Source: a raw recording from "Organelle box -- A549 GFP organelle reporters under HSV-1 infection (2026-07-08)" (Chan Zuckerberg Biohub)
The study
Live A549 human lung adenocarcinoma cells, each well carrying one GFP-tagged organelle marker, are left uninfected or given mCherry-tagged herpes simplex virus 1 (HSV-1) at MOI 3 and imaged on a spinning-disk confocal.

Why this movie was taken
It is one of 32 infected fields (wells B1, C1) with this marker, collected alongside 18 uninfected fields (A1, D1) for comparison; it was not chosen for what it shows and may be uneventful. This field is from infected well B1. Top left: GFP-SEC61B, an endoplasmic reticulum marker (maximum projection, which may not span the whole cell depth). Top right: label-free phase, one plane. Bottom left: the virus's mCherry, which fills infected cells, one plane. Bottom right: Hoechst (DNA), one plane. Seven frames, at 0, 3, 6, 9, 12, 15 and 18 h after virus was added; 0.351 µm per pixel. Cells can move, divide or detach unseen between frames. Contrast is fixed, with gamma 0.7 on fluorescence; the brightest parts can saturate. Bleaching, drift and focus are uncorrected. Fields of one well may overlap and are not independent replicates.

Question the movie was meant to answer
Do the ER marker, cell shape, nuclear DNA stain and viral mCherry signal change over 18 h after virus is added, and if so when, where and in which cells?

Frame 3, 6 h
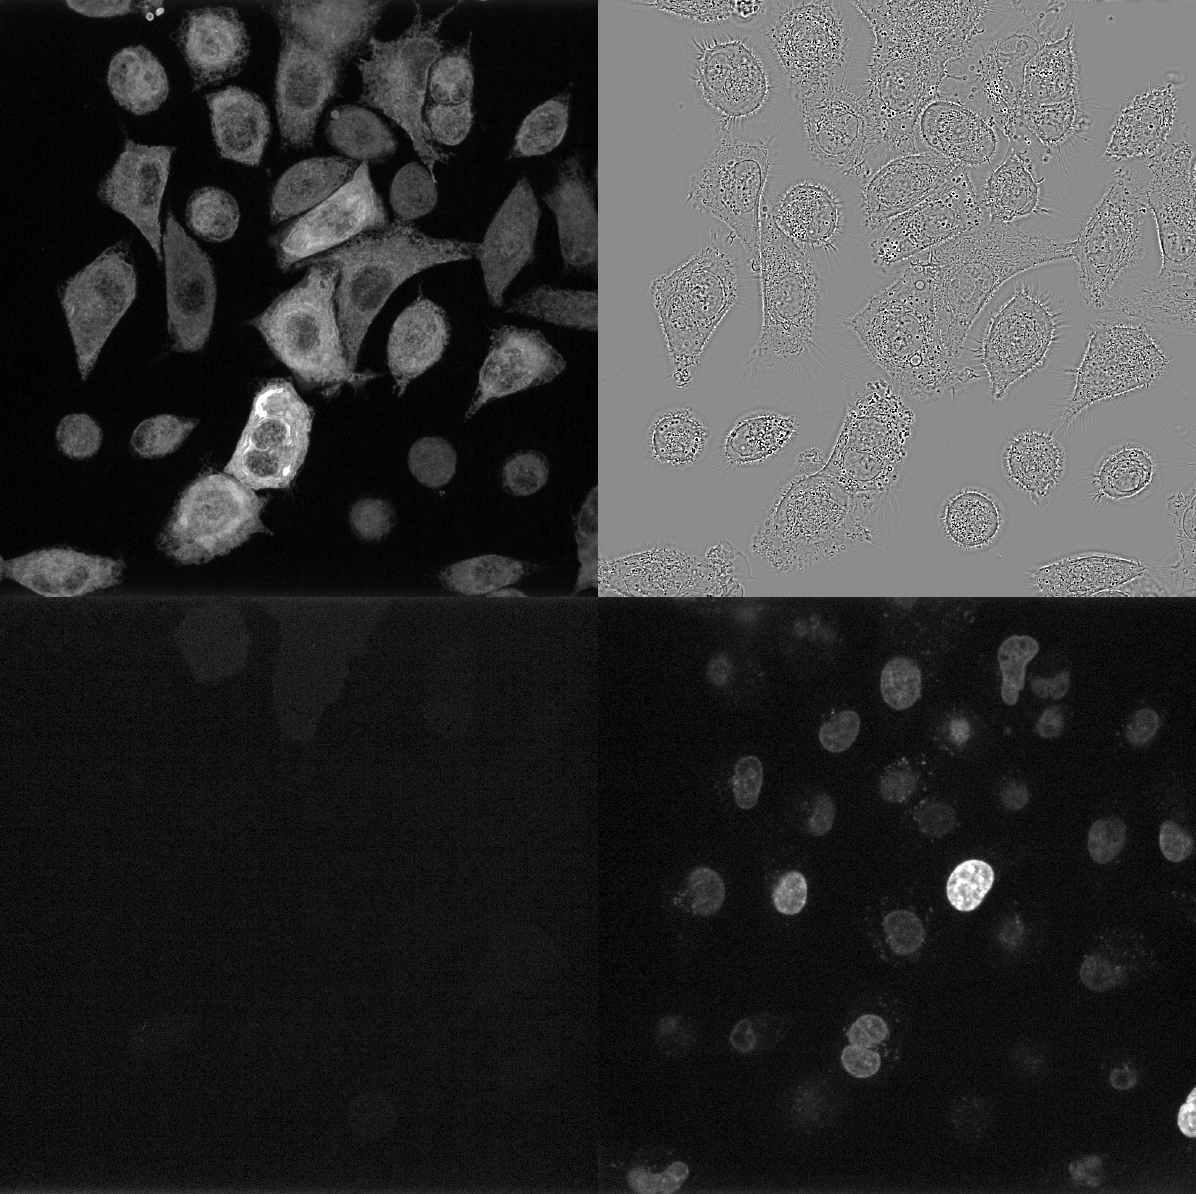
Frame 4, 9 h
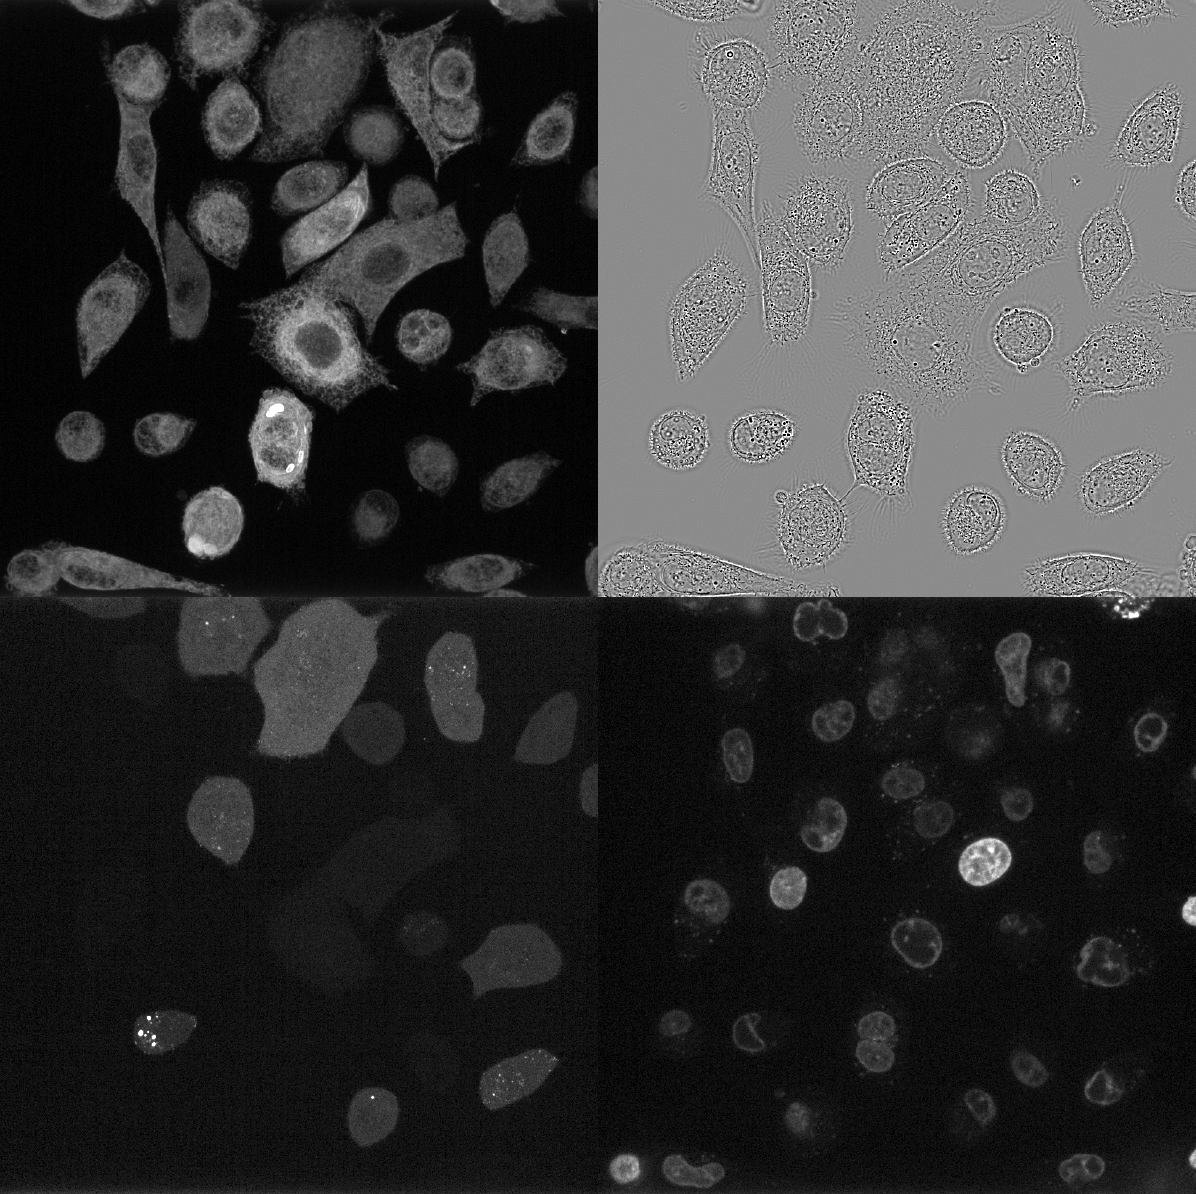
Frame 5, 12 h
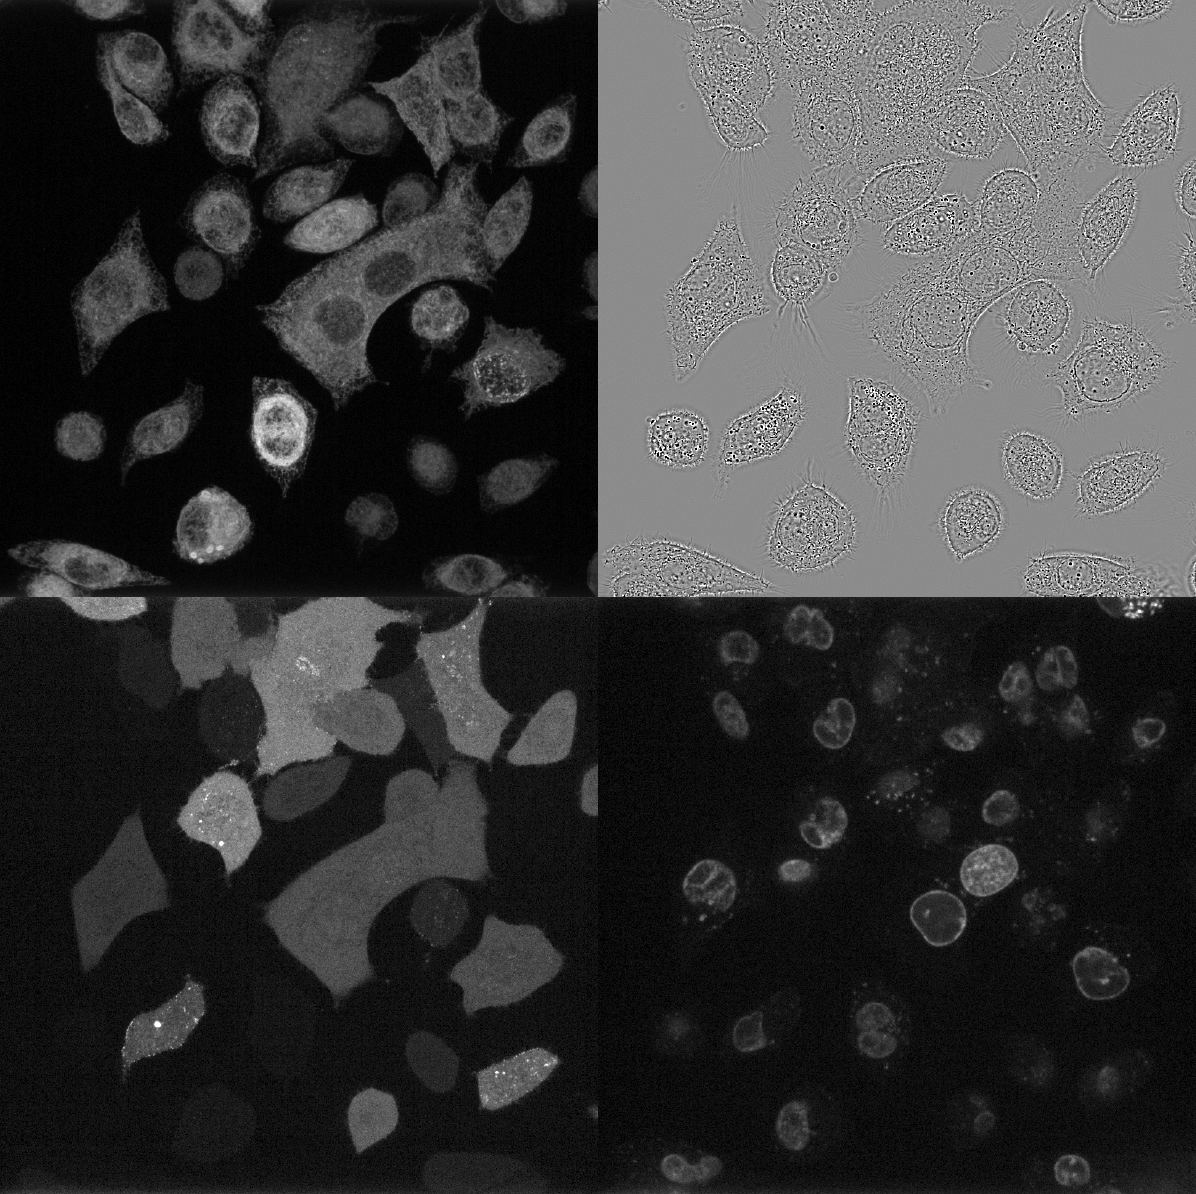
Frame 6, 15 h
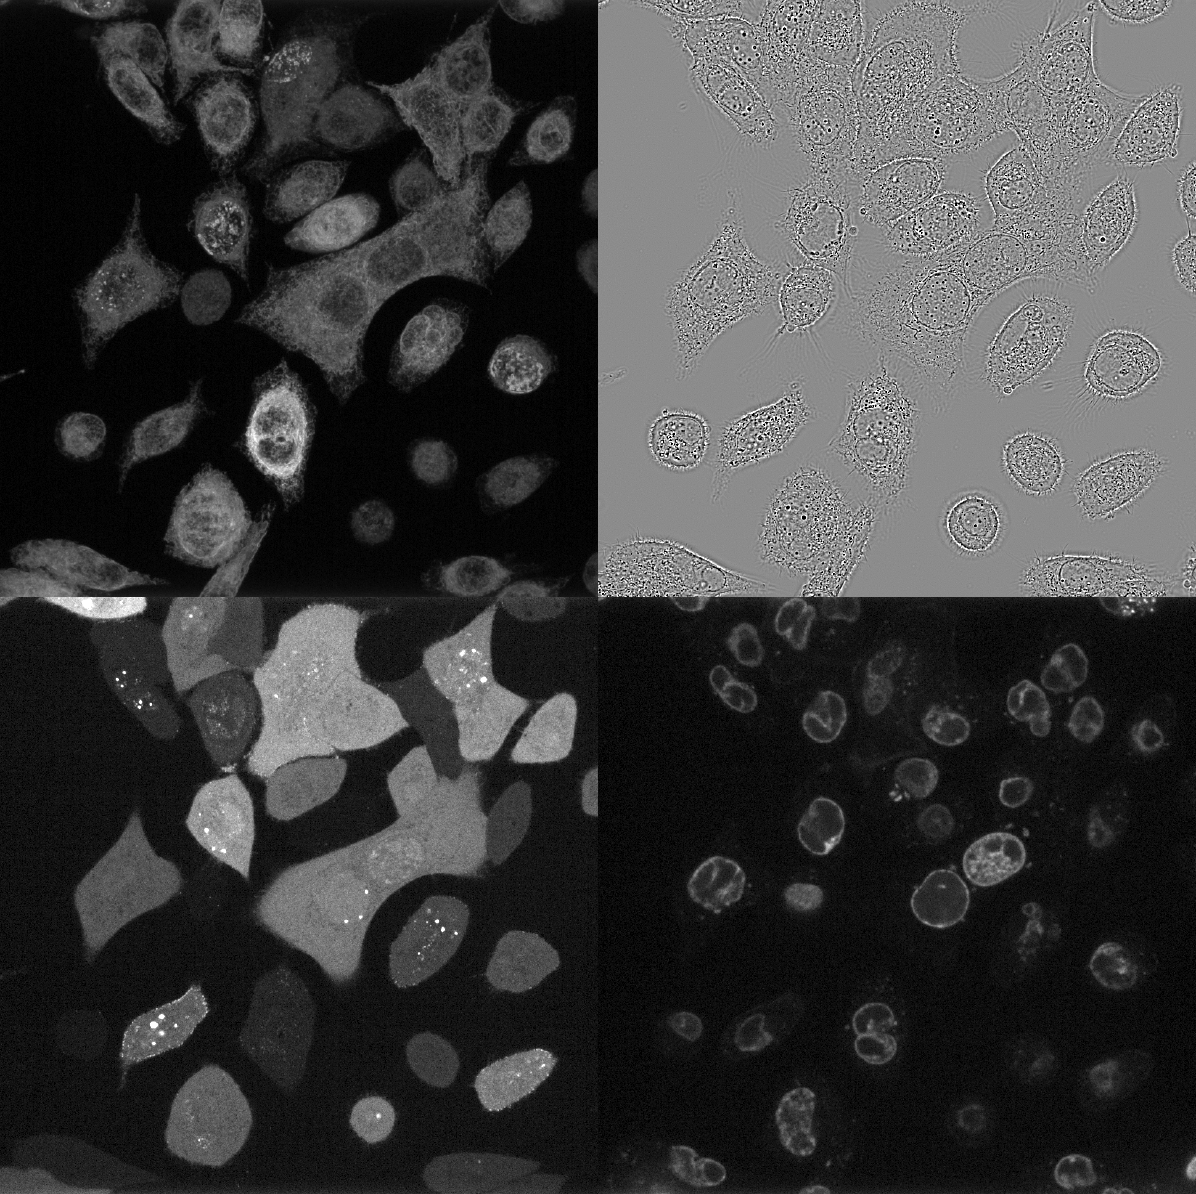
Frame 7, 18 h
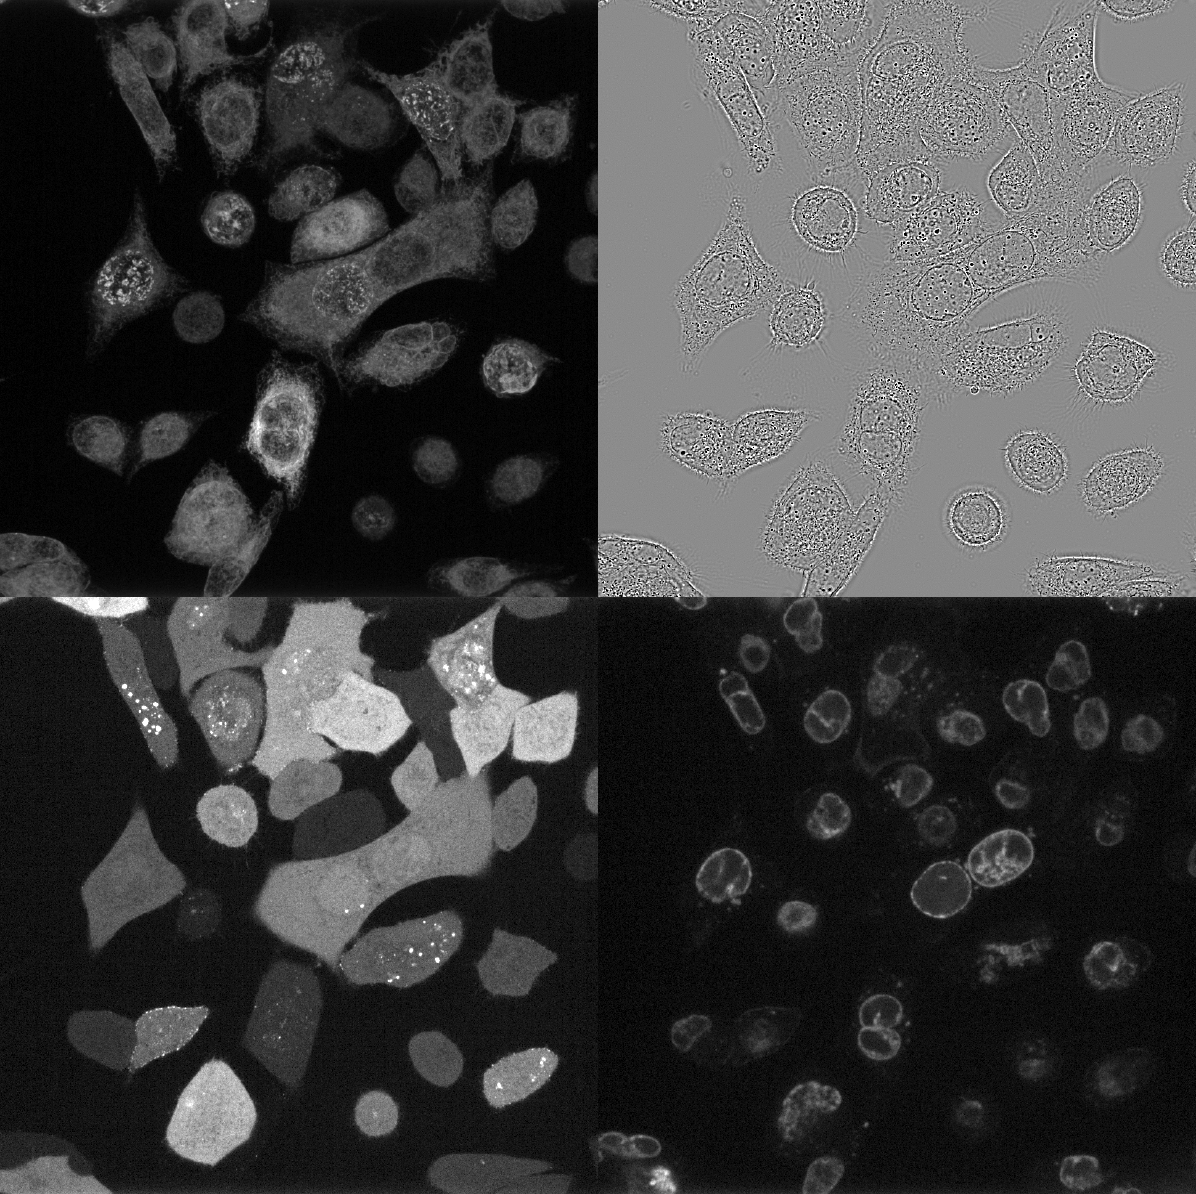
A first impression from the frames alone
Nuclei brought together by fusion hollow out of step, whereas both nuclei of the original binucleate cell are hollow by the same frame. Frames: in the central fused body one nucleus is rim-like by 12 h, while its once-brightest partner stays speckled, then shows coarse marginated chromatin at 15 h and is still clumping at 18 h. Both nuclei of the cell that was binucleate from 0 h are hollow by 15 h. Knowledge: chromatin displacement accompanies growth of HSV-1 replication compartments. Inference: each nucleus may keep its own clock, set by when and how many viral genomes arrived or by its DNA content or cell-cycle state, even after the cytoplasm is shared. The Hoechst-bright nucleus may resist or delay takeover. There is one example of each kind, at 3 h sampling.

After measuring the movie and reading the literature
Nuclei in fused infected cells hollow separately
In two of three merged herpes-infected cells that could be followed, one nucleus had already lost its DNA stain from the middle while another in the same merged cell stayed filled for about three to six hours more, a gap that may simply have been carried over from before the cells merged.

Untested first: no movie here labels viral genomes or replication proteins, times fusion better than 3 h, or shows how the same nuclei would have behaved unfused. Cause is therefore inferred.

As HSV-1 replicates, its compartments push host chromatin to the nuclear edge, so a DNA stain turns from filled to rim-like (PMC6832731). The first reader saw two nuclei brought together by fusion do this out of step, while two nuclei of a binucleate cell did it by the same frame.

Both are in the pixels. In the fused body the lower nucleus falls from a core/rim ratio of 0.72 at 6 h to 0.32 at 9 h, a frame earlier than reported; its partner is filled at 9 and 12 h (0.74, 0.73). By dark-area fraction the partner opens only at 15 and 18 h (0.17, 0.31), while both binucleate nuclei go from at most 0.08 at 12 h to about 0.42 at 15 h.

Across four infected movies, 2 of 3 stageable fused bodies show a clear lag. In C_1_4, two nuclei sharing a cell from the start are open at 9 h (0.43, 0.42), and one recruited between 6 and 9 h reaches that level at 15 h (0.00, 0.09, 0.42 at 9, 12, 15 h). B_1_14 shows no clear lag, and C_1_6's giant body is out of focus at 12 h. All 4 binucleate pairs examined hollow by the same frame. These bodies were chosen by eye and the contrast is not significant (p about 0.14).

Could the data handling create this? The DNA channel is one optical plane, not a projection; both nuclei are sharp in it, and the bright one is essentially unsaturated from 9 h. Gamma was removed. Uninfected nuclei almost never score hollow. A single plane can miss holes above or below it, and 3-h sampling can turn a short lag into a frame or hide one. The dark-area measure failed on the enlarged early nucleus at 15-18 h and on B_1_14 at 9 h.

Timing changes the meaning. mCherry is already continuous at 9 h although ER brightness is not, so the nuclei differed in the first joined frame. Sharing did not erase the difference within 3-6 h; nothing shows it arose there.

The idea that a Hoechst-bright nucleus resists is weakened: the late C_1_4 nucleus was ordinary in brightness, and brightness did not predict hollowing in 62 roughly tracked nuclei.

Nearest known work: onset differs by over 3 h between separate cells, attributed mainly to nuclear events (PMC5671993). What is left as new is that such a difference can persist inside one fused cell, seen in two bodies.

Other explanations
1. A nucleus-specific brake that persists after sharing (few genomes, DNA content, cell cycle). Not excluded, about 25%. The early nucleus's cell had no mCherry lead at 6 h (17.2-17.7 against 17.9-18.3 grey, background 16.4), but that is barely above background.
2. High Hoechst or DNA content delays takeover. Weakened, about 10% and overlapping rival 1. The late C_1_4 nucleus was no brighter than its siblings at 0 h (214 against 218, 216), and bright binucleate nuclei (616-658) hollowed by 15 h. Starting brightness did not predict the 12 h ratio in 62 tracked nuclei (rho -0.03, p 0.82); tracking was not validated and the ratio misses off-centre holes. For this rival: the late main nucleus was the brightest measured (849 at 0 h, partly saturated).
3. Late nucleus out of focus. Under 5%: speckle and rim are sharp in the same plane as its partner. Focus does prevent staging of C_1_6 at 12 h.
4. Cells joined only after 9 h. About 20%, since ER brightness still differs at 9 h; compatible with the best explanation and shortens the shared period.
5. Binucleate synchrony reflects one origin and dose, not shared cytoplasm. Compatible with the best explanation.
6. Chance: with 3 fused bodies and 4 binucleate pairs the contrast could be luck (p about 0.14).

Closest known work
Nearest: PMC5671993 (opened at passages). Onset of HSV-1 gene expression differs by more than 3 h between cells at MOI 5, and the authors place the major source of variation within the nucleus. Same: timing variability tied to nuclei. Different: separate cells. Left as new: the difference persisting between nuclei inside one fused body, in 2 of 3 bodies.
PMC6832731 (opened at passages): replication compartments grow (10 to 110 µm3 between 6 and 11.5 h) and chromatin is pushed to the rim. Same nuclear change; the passages read do not compare nuclei sharing a cytoplasm.
PMC5676043 (opened at passages): cell-cycle position helps predict which cells start viral expression; separate cells.
PMC5962101 (opened at passages): salubrinal-induced HSV-1 syncytia; nuclei are counted, not staged, in the passages read.
PMC10718459 (opened at passages): new capsids are kept from docking at nuclear pores, one conceivable reason why a lagging nucleus gains no genomes after fusion (inference).
PMC13757682 and PMC9431706, opened at passages: nothing on staging nuclei in fused cells.

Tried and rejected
Automatic outlines cut hollow touching nuclei badly, so ratios from them were dropped for hand-centred ray profiles with centre jitter. A a check centre off the 9 h early nucleus gave 1.11; recentring gave 0.32. Dark-area fraction was added for off-centre holes; it fails on the early main nucleus at 15-18 h and on B_1_14 at 9 h. Excluded: C_1_4's three-nucleus cell (out of focus at 6-9 h) and the adjacent pair at top right of the main movie (mCherry continuous by 9 h but an ER boundary persists, and one nucleus is out of focus at 9-12 h). Hoechst brightness as cause was not supported. Ten literature searches, open titles and abstracts only, found no report of out-of-step nuclei in an HSV-1 fused cell.

